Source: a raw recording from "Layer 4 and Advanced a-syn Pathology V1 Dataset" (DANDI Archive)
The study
Alpha-synuclein preformed fibrils, which seed Lewy-like aggregates, were injected into mouse primary visual cortex (V1). Neuronal calcium was then imaged in vivo, in layer 4 at 3-6 months after injection and, in a different mouse line, at an advanced stage.

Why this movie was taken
It is one of many runs collected to follow V1 activity. It shows live Scnn1a-Cre:GCaMP8s mouse 1273 at 3 months; whether this mouse got fibrils or was a control is not stated. The run is labelled DG, read as drifting gratings; stimulus times are not stored. Two-photon GCaMP8s, mainly in layer 4 excitatory neurons, brightens when they fire; it does not label aggregates. Left: fluorescence, fixed contrast. Right: same field, dF/F above each pixel's 30th percentile in this clip, black 0% to white +76%; fine speckle is noise and embossed edges are tissue motion. The clip is 150 frames, 0.4 s apart (0-59.6 s), each averaging 4 raw frames, from raw frames 691-1290 of 1500, so brief events are blurred. Frames were rigidly aligned, smoothed and downsized; bleaching was not corrected. Scale is unknown; the view may be rotated or mirrored.

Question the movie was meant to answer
Which cells or areas change in calcium signal during the visual stimulation run, when, and how much do they change together?

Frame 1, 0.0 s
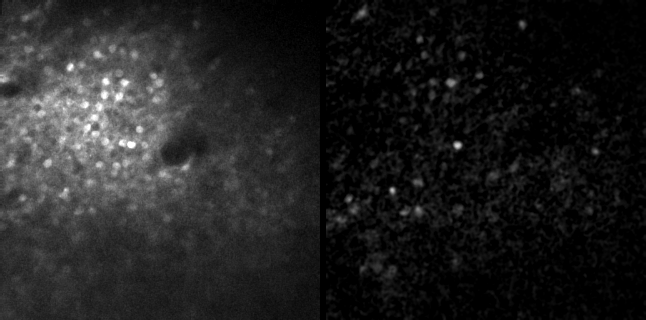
Layer 4 of mouse V1 is the main cortical entry point for visual signals: its excitatory neurons receive thalamic input, excite one another, are restrained by local inhibitory cells, and pass activity largely to layer 2/3. In other recordings from mouse V1, a grating drives the neurons tuned to its orientation and direction, and because these preferences are intermixed, responders lie scattered among silent neighbours. Spikes open voltage-gated calcium channels, and the calcium entering the soma brightens GCaMP8s, so the signal follows firing indirectly and outlasts it. The run can show which cells are recruited and whether they act together; any effect of alpha-synuclein seeding cannot be judged here, since this mouse's treatment is not stated.

At this moment the network is sparsely active. Packed labelled somata sit in a haze of neuropil, and the dark gaps beside them are probably blood vessels, which lack the indicator. Only a few separate cells stand well above their own baseline, the strongest a core soma on the side of the cluster facing the large vessel, with others in the upper and lower cluster. Many somata that are bright in raw fluorescence show little dF/F, so their brightness probably reflects indicator content or resting calcium more than current firing. The neuropil shows no broad rise, which argues against a population-wide volley, but whether a grating is on is unknown.

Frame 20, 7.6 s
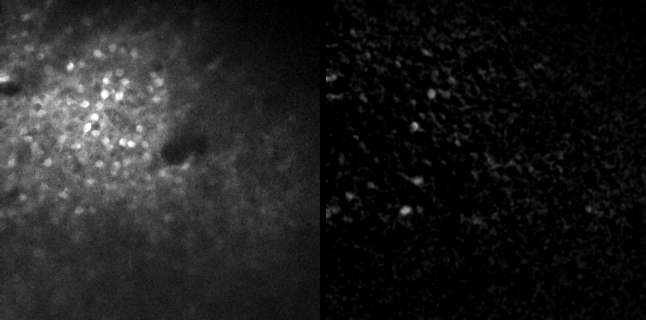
Layer 4 passes activity from cell to cell here rather than firing as a block. The core soma facing the large vessel stays above baseline from 0 to 6.4 s, then has fallen by 7.6 s. GCaMP8s has a half-decay of about 0.2 s in mouse brain (PMC10060165), so this cell probably kept firing or fired repeated bursts. A lower-cluster cell that was up at the start has dimmed by 1.2 s and returns only weakly around 2.8 s, while a soma at the lower cluster edge jumps at 1.2 s and stays raised for seconds. An upper-cluster soma peaks around 1.2–2.4 s and fades, while a neighbour remains active at 7.6 s.

Two adjacent lower somata rise together at 4.0 s, but one peaks then and the other not until 7.6 s, when another cell in the cluster core also appears. Such staggering could reflect different tuning as gratings change, or spontaneous firing; without stimulus times I cannot tell.

From 4.4 to 5.6 s the whole field drops. The tissue between cells loses 11–13% below its usual level while quiet somata lose only 5–7% and stay sharply outlined. Dimmer light would scale both alike and a focus change would blur them, so a shared lull in the axons and dendrites filling the tissue is likelier.

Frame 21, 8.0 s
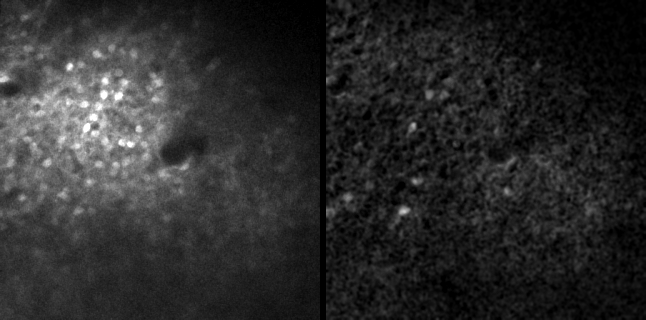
The already active layer 4 cells mostly carry their activity over, while the tissue around them takes on a broad, low rise in signal. The two brightest lower somata, the cell in the cluster core and the upper-cluster neighbour all remain above baseline at 8.0 s. The upper one looks weaker, as expected if its firing has slowed and calcium is being cleared.

The diffuse rise, about 10% in one step, fills the spaces between somata, while the large vessel and several cell-sized spots lag behind. That pattern fits calcium entering a dense mesh of axons and dendrites, driven perhaps by a grating or by arousal. The cells shift only a fraction of a pixel and keep their outlines, and quiet somata, although about 1.5 times as bright as the tissue around them, gain only about 1.25 times as much light. Brighter illumination would have scaled both alike, so shared neuropil activity is the better reading. Its reach into weakly labelled tissue agrees: in layer 2/3 of mouse V1, neuropil signals are coherent over at least 200 μm (PMC5519560). A small spot near the vessel, probably a soma, also appears.

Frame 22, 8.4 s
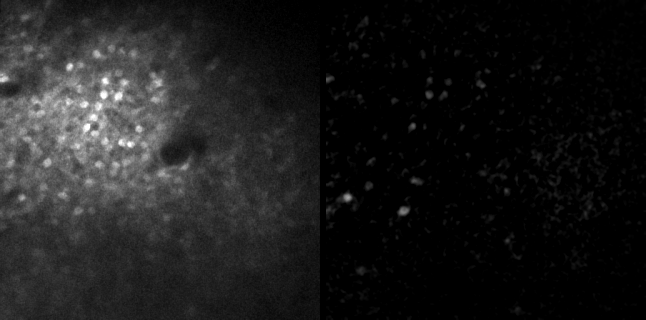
The brief field-wide rise has gone within one 0.4 s step, leaving a sparse set of layer 4 somata still loaded with calcium. The space between cells falls to baseline or below across the cluster, while weakly labelled tissue beyond the large vessel keeps a faint signal. GCaMP8s halves in about 0.2 s in mouse brain (PMC10060165), so a fall this fast is what clearance from axons and dendrites would give once their firing stops. Quiet somata again change less than their brightness predicts for dimmer light, so the 8.0 s rise probably was a short population volley, though what drove it is unseen.

One lower soma, toward the edge of the cluster, holds its signal through this drop, so it probably kept firing. The other bright lower soma stays high, though dimmer. Several upper-cluster somata now stand out faintly together, which could be weak shared recruitment, perhaps by a grating, or cells left visible as the haze around them clears. The small spot near the vessel fades with the background, so its recruitment remains unconfirmed.

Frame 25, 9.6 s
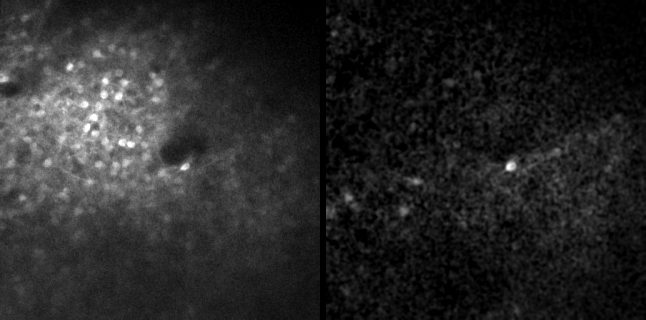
A single layer 4 neuron at the large vessel's lower margin has probably just fired a strong burst. Its soma sits near baseline through 9.2 s, then becomes the brightest dF/F spot at 9.6 s. It is not the core cell that was active early: that one lies further into the cluster and is only weakly raised now. A new neuron has therefore been recruited, by a preferred stimulus or spontaneously. A thin process runs outward from near it. That could be its dendrite, filled with calcium as spikes spread back from the soma, but it could also belong to another cell in the newly brightened tissue.

Its rise far exceeds the faint background increase, which follows a field-wide drop at 8.8 s. That drop and recovery are again smaller in quiet somata than dimmer or brighter light would make them, so they fit a lull and return of shared neuropil activity, and the return is strongest in the tissue below and beyond the vessel. The two lower somata stay visible through the drop; one is dimmer by 9.6 s, consistent with slowing fire and calcium clearance, while the other recovers with the background. The faint upper-cluster group does not persist, weakening the idea of shared recruitment among those cells.

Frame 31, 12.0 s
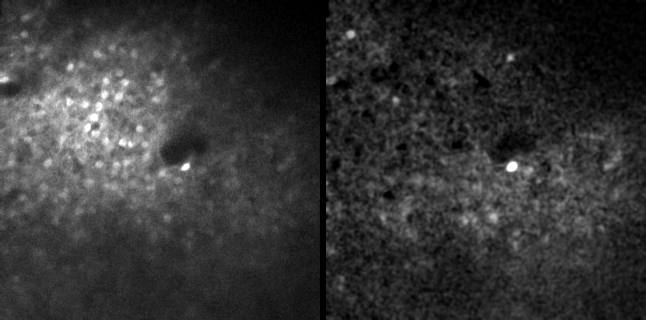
The layer 4 neuron at the large vessel's margin moves into sustained firing: its soma climbs from 9.6 to 10.0 s and stays at the top of the dF/F scale through 12.0 s. Because GCaMP8s would decay within about a second of a single burst, repeated spiking probably keeps calcium entering, though saturation hides any change in rate. The long outward process fades by 10.4 s while the soma stays at its brightest, so my dendrite reading at 9.6 s now looks weaker. A short process on the soma's other side is a better candidate for a proximal dendrite.

Several scattered somata join between 10.0 and 10.8 s, including a lower pair and a cell beside the far-side vessel. They brighten as the background falls, which supports genuine, partly overlapping recruitment, perhaps by a grating. The far-side cell then fades. From 11.2 s a haze rises across the field, and at 12.0 s it becomes regional, about 27% up below and beyond the large vessel against 8–12% elsewhere. The vessel itself only fails to brighten, staying above its usual level, and cells nearby keep their outlines, so local activation of axons and dendrites is likelier than a focus shift, perhaps by input to that part of the map.

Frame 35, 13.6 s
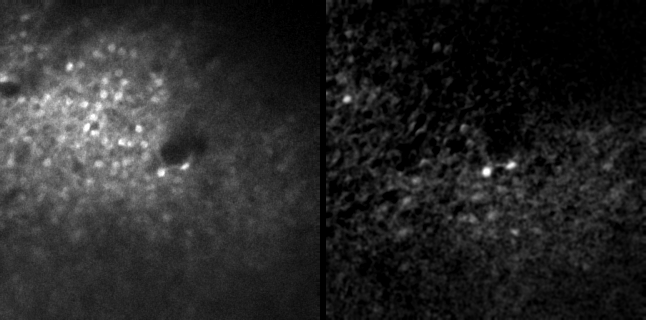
Activity beside the large vessel passes from one layer 4 neuron to include its neighbour, with no sign of the whole population joining. The long-active soma stays bright through 12.4 s, then dims stepwise to 13.6 s while remaining above baseline, so its firing has probably slowed and calcium is being cleared. The neighbour is only modestly raised at 12.4–12.8 s, rises sharply by 13.2 s in both raw fluorescence and dF/F, and stays high. This overlap could reflect different tuning or response timing; it does not show that one cell drives the other.

A core soma peaks briefly at 12.8 s, while another near the far-side vessel builds to 13.6 s, so recruitment stays scattered and staggered. The thin line between the two vessel-side cells may be a dendrite, but it follows the vessel margin, so wall movement could contribute. The haze below and beyond the vessel flickers, rising at 13.2 s and receding by 13.6 s, and embossing then indicates tissue motion, but the neighbour's rise came first, favouring real firing.

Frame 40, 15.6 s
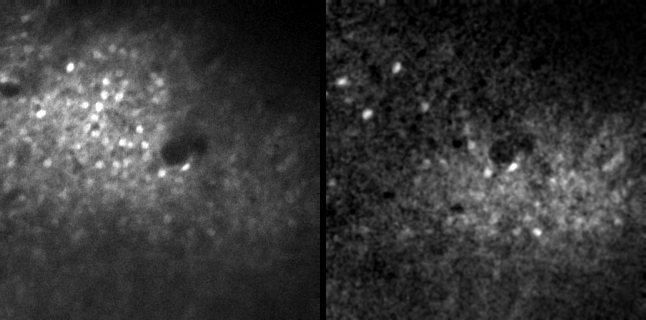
Firing spreads to a new, scattered set of layer 4 neurons across the cluster while the pair beside the large vessel shifts balance. The neighbour that rose at 13.2 s stays high through 14.0 s, then drops by 14.4 s to about 50% above its baseline, as expected when spiking slows and calcium is cleared. The long-active soma at the vessel margin brightens again and remains high, so it probably resumed firing.

Near the far-side vessel, one soma fades as the one beside it rises by 14.4 s. More cells appear at 14.8 s: one keeps its signal, while a core soma peaks at 15.2 s and falls. An upper-cluster soma and one beyond the large vessel join at 15.6 s. This turnover could reflect changing gratings or spontaneous activity.

Haze below and beyond the vessel flickers at 14.0 s and returns more strongly by 15.6 s, near 40% in the brightest region against about 10% in the cluster. The vessel brightens a little rather than darkening and cell outlines hold, so regional neuropil activation is likelier than a focus shift. The line along the vessel margin strengthens and weakens with this haze, so it may belong to that neuropil rather than to either soma.

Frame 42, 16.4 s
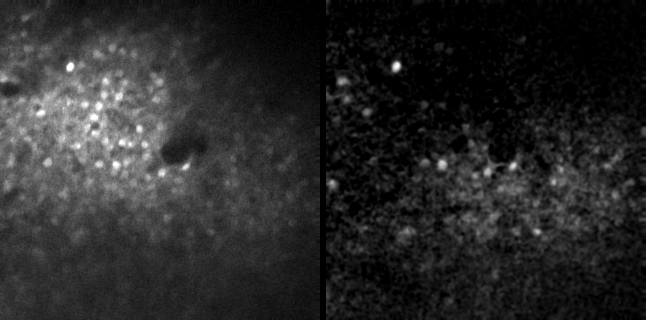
Layer 4 activity turns over again: two neurons strengthen while several that were active let their calcium fall. The upper-cluster soma that joined at 15.6 s climbs to the top of the dF/F scale by 16.0 s and stays there, so it probably kept spiking. A lower-cluster soma, only weakly raised at 15.6 s, doubles its dF/F by 16.0 s, in raw fluorescence too, then partly dims by 16.4 s. Both rise as the background falls, which supports their own firing. Meanwhile the two somata near the far-side vessel dim, one steeply by 16.0 s, and the cell beyond the large vessel fades more gradually, as expected when spiking slows. The vessel-side pair remains above baseline but is weaker by 16.4 s.

The haze leaves the upper cluster first and lingers below the vessel. Cells keep their outlines in both places, so the regional difference probably reflects neuropil that stays active longer there. At 16.0 s the line between the vessel-side cells traces the vessel's rim and stays bright with the haze, so it may be neuropil lying against the wall rather than a dendrite of either cell.

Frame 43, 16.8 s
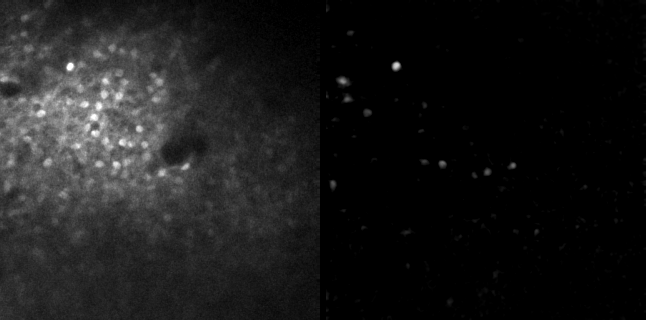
The same scattered layer 4 neurons still hold raised calcium at 16.8 s, while the signal around them falls to baseline or below in a single 0.4 s step. The upper-cluster soma remains the brightest. The lower-cluster soma, the vessel-side pair and the cells near the far-side vessel also persist, though dimmer. Quiet somata lose about 1.2 times as much light as the tissue between them, although they are about 1.5 times as bright; dimmer light would have cost them in proportion. With a GCaMP8s half-decay near 0.2 s (PMC10060165), the fall therefore fits shared axons and dendrites ceasing to fire, as at 5.2 and 8.8 s, although a smaller change in light level cannot be excluded. Whether inhibition or loss of drive ended it is not visible. Because that neuropil overlies the cells, part of each soma's dimming comes from it, so slower firing cannot be read cell by cell yet.

The haze below the large vessel collapses with the rest, from about 20% above its usual level to below it. The rim line between the vessel-side cells vanishes with it while both somata remain, again tying that line to the neuropil rather than to a calcium-filled dendrite. No clear new recruitment appears.

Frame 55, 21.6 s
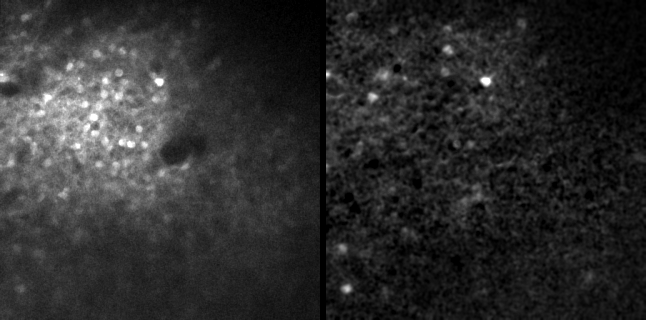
Layer 4 replaces nearly all of its active cells over these 5 s, again one by one. The upper-cluster soma fades by 17.6 s and nears baseline by 19.2 s even as the background recovers, so its firing has probably slowed and calcium is being cleared; the lower-cluster soma and vessel-side pair also fade. Meanwhile, a soma near the far-side vessel peaks around 17.6–18.4 s, then declines. By 18.4 s a cell at the cluster edge facing the large vessel joins and stays up through 20.0 s. A distant, sparsely labelled cell also joins and is still up at 21.6 s, outlasting one short burst. A core soma appears only around 20.0 s.

At 21.2 s several separate cells start together, an upper cluster-edge soma most strongly: it nears the top of the dF/F scale then, reaches it at 21.6 s and brightens in raw fluorescence, fitting a burst. These cells lead the field-wide rise that follows at 21.6 s, so they are probably newly firing rather than newly revealed. Somata and surrounding tissue rise nearly in proportion in this step, so brighter light could contribute to it. Changing gratings or spontaneous activity could explain the turnover.

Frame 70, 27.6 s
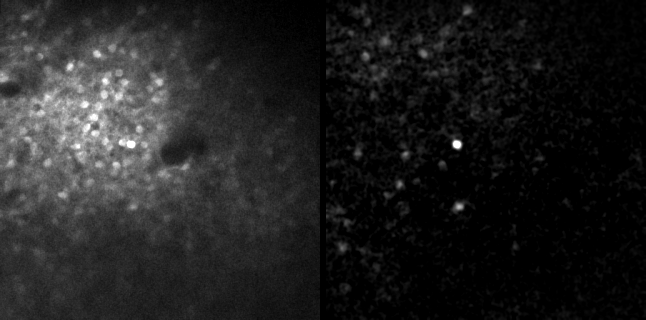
Layer 4 activity passes through a series of separate neurons and ends concentrated in one. The upper cluster-edge soma stays at the top of the scale through 23.6 s, then fades stepwise to near baseline by 27.6 s, as expected when spiking slows and calcium is cleared. A core soma appears at 24.4 s and is much dimmer by 25.6 s, fitting one brief burst, whereas a soma below the cluster stays raised from 22.0 s onward, so it probably fired repeatedly; a lower-cluster soma joins it at 24.8–26.4 s. Two upper-cluster somata overlap around 25.6–26.4 s, then dim.

One core neuron facing the large vessel, the cell that led at 0–6.4 s, jumps to the top of the dF/F scale between 25.6 and 26.4 s and holds, in raw fluorescence too. Its adjoining somata stay quiet and the background falls, favouring its own spiking over focus. Different tuning or spontaneous firing could explain this selectivity. A faint process beside it at 26.4 s may be a dendrite, but does not persist.

At least one faint newcomer from 21.6 s outlasted the background rise, supporting real firing there.

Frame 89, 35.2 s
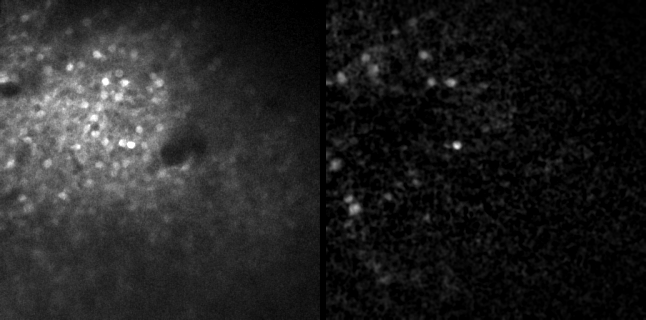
The core layer 4 neuron facing the large vessel ends its long dominance, and activity passes to scattered cells in the upper and lower cluster. Its soma stays at the top of the dF/F scale through 31.2 s, about 5 s in all, so it probably kept spiking, although slow calcium clearance could contribute. By 32.8 s it drops, and it stays lower but still raised at 34.0 s although the background has brightened, so its firing has probably slowed without stopping. The soma below the cluster also stays raised through 31.2 s, then is lost by 32.8 s.

An upper-cluster soma peaks around 30.0 s, and one toward the far-side vessel around 31.6 s. Another upper soma fires twice, peaking at 30.8 s and, after dimming, again at 34.0–34.4 s, then fades as its neighbour brightens at 35.2 s. A lower cluster-edge soma joins by 32.4 s and holds. This order could reflect differing tuning or spontaneous firing; it does not show that one cell drives another.

The field falls at 28.8 and 32.0–32.8 s and rises at 30.4 and 34.0 s. Somata and the tissue between them change almost in proportion at 28.8 and 30.4 s, so light level could contribute there, while cell outlines stay sharp and make focus unlikely; shared neuropil activity remains possible for all of these swings.

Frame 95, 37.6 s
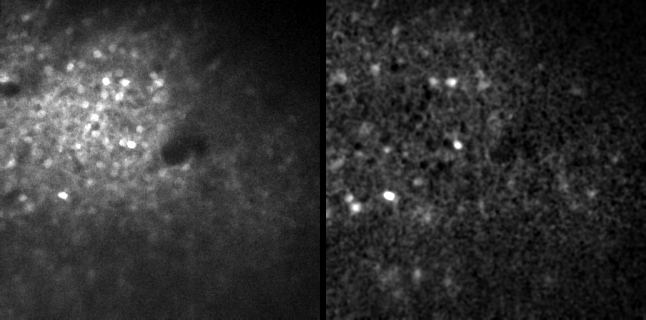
A lower-cluster layer 4 neuron starts a strong, sustained bout of firing while several already active cells keep theirs going. Its soma is faint at 35.2 s, rises by 35.6 s, reaches the top of the dF/F scale by 36.0 s and holds through 37.6 s, in raw fluorescence too. The rise comes as weakly labelled tissue darkens, so focus or light level is a poor explanation. The plateau outlasts one short burst, so spiking probably continues.

The core neuron facing the large vessel dims from 36.0 to 36.8 s, then climbs back to the top of the scale by 37.6 s, far more than the background gains, so it probably fired again. A lower cluster-edge pair stays raised throughout, and an upper-cluster pair strengthens at 37.2 s, while another upper-cluster soma fades early. Overlap among these separated cells could reflect a shared stimulus or coincidental spontaneous firing.

Blurred spots in the sparse tissue below the cluster appear by 36.4 s, before the field brightens; they may be active somata slightly out of focus. The field-wide rise at 37.2–37.6 s lifts the tissue between cells by about 12% but quiet somata by only 9%, which fits a shared surge in axons and dendrites better than brighter light.

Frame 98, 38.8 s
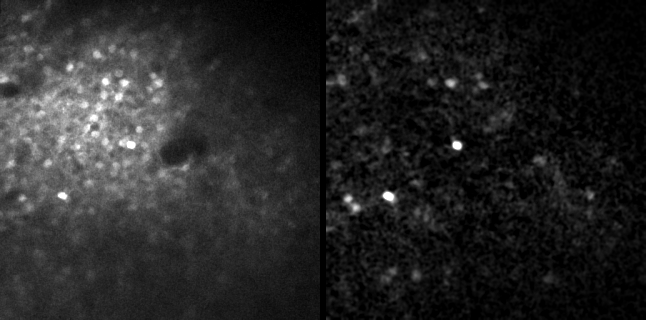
The core layer 4 neuron facing the large vessel keeps up its resumed firing, and the lower-cluster neuron sustains its own bout. The core soma stays at the top of the dF/F scale from 37.6 to 38.8 s while the tissue around it darkens, so its recovery is real spiking rather than background. The lower-cluster soma also stays at the top, about 3 s after it got there, which favours repeated spiking, although saturation hides any slowing in either cell.

Other cells diverge. In the lower cluster-edge pair, one soma dips and returns while the other dims. In the upper-cluster pair, the weaker soma is nearly lost by 38.8 s and its neighbour dims but remains raised. The background loss probably contributes to these declines, but the cells' unequal changes suggest that firing also differs among them.

The field-wide rise recedes, including in weakly labelled tissue, as a brief shared neuropil surge would when its calcium clears. Faint spots below the cluster outlast it, supporting active, slightly out-of-focus somata there.

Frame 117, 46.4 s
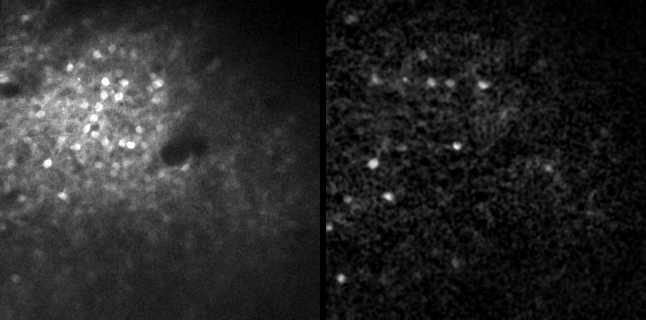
Layer 4 ends one round of sustained firing and starts another in different neurons. The lower-cluster soma dims by 42.4 s and is weak by 44.0 s, while the core neuron facing the large vessel holds until about 43 s, then falls. Their separate declines fit each cell slowing its own firing, followed by calcium clearance; both stay above baseline, and the lower one partly recovers by 46.4 s.

The upper-cluster pair alternates: its weaker member leads at 40.4–42.4 s, then its neighbour at 43.2–45.2 s. A third soma in the same row, at the cluster edge, joins at 40.8 s, holds near the top of the scale to 42.8 s and is still raised at 46.4 s. Embossing around 40.4–41.6 s shows tissue motion, but these cells outlast it, favouring real spiking. Another upper soma peaks with that motion and fades, so it is less certain.

A soma at the cluster's lower flank builds from 44.0 s and brightens by 46.4 s, joined by a distant cell in the sparse tissue below. Both show through the field-wide drop at 44.4–45.2 s, which supports genuine recruitment, whether stimulus-driven or spontaneous.

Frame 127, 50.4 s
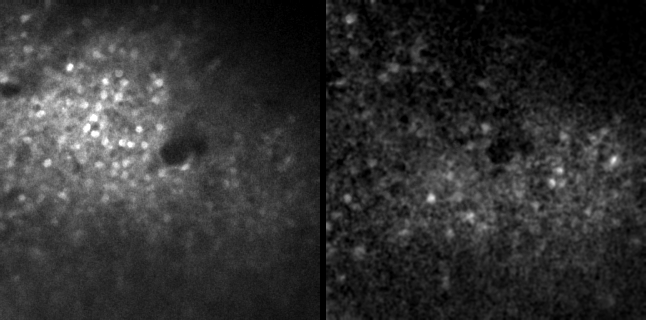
Layer 4's previous set of active neurons winds down, and activity shifts to tissue below and beyond the large vessel. The upper-cluster row and the core soma facing the large vessel survive the field-wide drop at 47.2 s, then fade to near baseline by 50.4 s, as expected when spiking slows and calcium is cleared. The lower-flank soma dims, recovers to a second peak at 48.8 s and is faint by 50.4 s, so it probably fired again in between.

One cell beyond the large vessel peaks at 48.4 s and is faint by 49.6 s, before the haze is strongest, fitting a brief burst.

A mild haze builds from 48.8 s, and at 50.4 s it becomes regional: the tissue below and beyond the vessel stands about 26% above its usual level while the cluster stays near 10%, and several somata there and in the lower cluster rise together. The same region hazed over at 12.0 and 15.6 s. Cell outlines hold and neither the vessel nor the upper cluster falls below its usual brightness, so regional recruitment by a stimulus or arousal is likelier than tilt or a focus shift.

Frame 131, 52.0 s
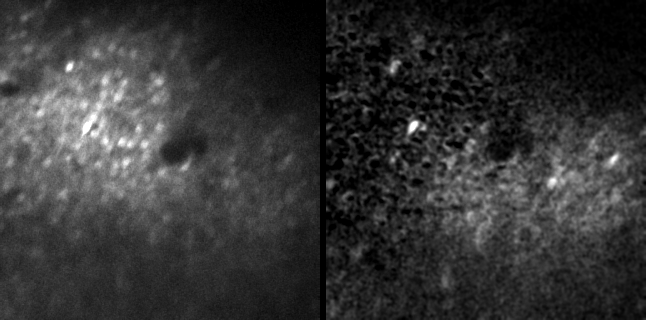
Layer 4 keeps a few neurons active beyond the large vessel while the surrounding tissue's signal rises further. One far soma stays raised throughout, outlasting a single short burst, so it probably keeps spiking. Another dims at 50.8 s and then rebrightens to 51.6 s, fitting renewed firing, while its neighbour weakens against the haze. The lower-cluster soma dims by 51.6 s, against brightening surroundings, as expected when calcium is cleared.

The haze strengthens through 51.6 s to nearly 40% above the region's usual level, about four times the rise in the cluster, while somata stay sharp and the upper cluster hardly changes. Regional activation of axons and dendrites is the best reading; what drives it is not visible.

At 52.0 s somata streak and dark cell-sized spots fill the upper cluster: the tissue moved, perhaps because the mouse did. Locomotion increases visual responses of mouse V1 pyramidal neurons in other work (PMC5030095), so arousal could link the two, but behaviour is unseen and the haze began more than a second earlier. A core soma had begun rising by 51.6 s, so some firing is likely, but its jump at 52.0 s is inseparable from the smear.

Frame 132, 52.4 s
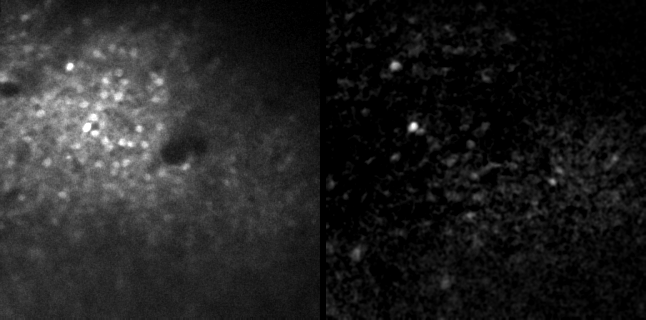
The layer 4 tissue settles, and two cluster neurons prove to be firing in their own right: the core soma and an upper-cluster soma. Both were streaked at 52.0 s; by 52.4 s they are compact, remain well above baseline and are bright in raw fluorescence, although their surroundings have darkened. The core soma's jump, which I could not separate from the smear, therefore now looks largely like real spiking, probably with calcium still high from it.

Beyond the large vessel, one soma stays raised but dimmer and the other is nearly lost. Slower firing may contribute, but the background falls with them.

The haze there collapses within 0.4 s, from about 36% to 8% above its usual level, along with a smaller fall elsewhere. GCaMP8s halves in about 0.2 s in mouse brain (PMC10060165), so this speed is compatible with axons and dendrites clearing calcium after their drive stops. It does not argue against regional neuropil recruitment, and a faint regional remainder is left. That the volley ended as the tissue moved could mean a change of behavioural state, but neither is recorded. Two faint, blurred spots in the sparse tissue below the cluster remain visible through the drop and may be active somata slightly out of focus.

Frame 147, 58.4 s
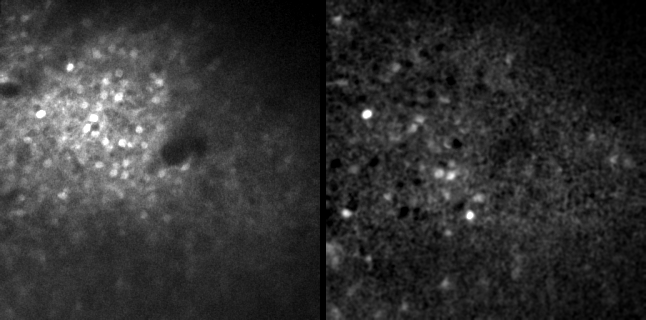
Layer 4 hands its strongest activity from the core and upper-cluster neurons to separate cells near the far-side vessel and in the lower cluster. The core soma brightens again at 55.2 s, then weakens by 58.4 s against a brighter background, fitting renewed firing followed by calcium clearance. The upper-cluster soma is nearly lost at 54.4–55.2 s yet returns by 56.0 s as the field drops, so it probably fired again.

The soma near the far-side vessel climbs in stages from 53.6 s to the top of the scale at 58.0–58.4 s, while a lower soma is strong by 55.2 s and peaks at the end. Both dip but show through the drop and brighten in raw fluorescence, supporting sustained spiking, whether stimulus-driven or spontaneous. An adjacent lower-cluster pair and a soma at the lower cluster edge rise together from 57.2 s, perhaps from shared input.

The field itself sinks twice, at 53.2 and 56.8 s, about 16% below its usual level, and recovers each time. Quiet somata sink only about 11%, so these deepest lulls fit shared neuropil falling silent better than dimmer light. At 58.4 s the tissue brightens broadly; the cell-sized dark spots are probably somata quieter than their own baseline standing in that haze. The region beyond the large vessel shows no selective rise yet.

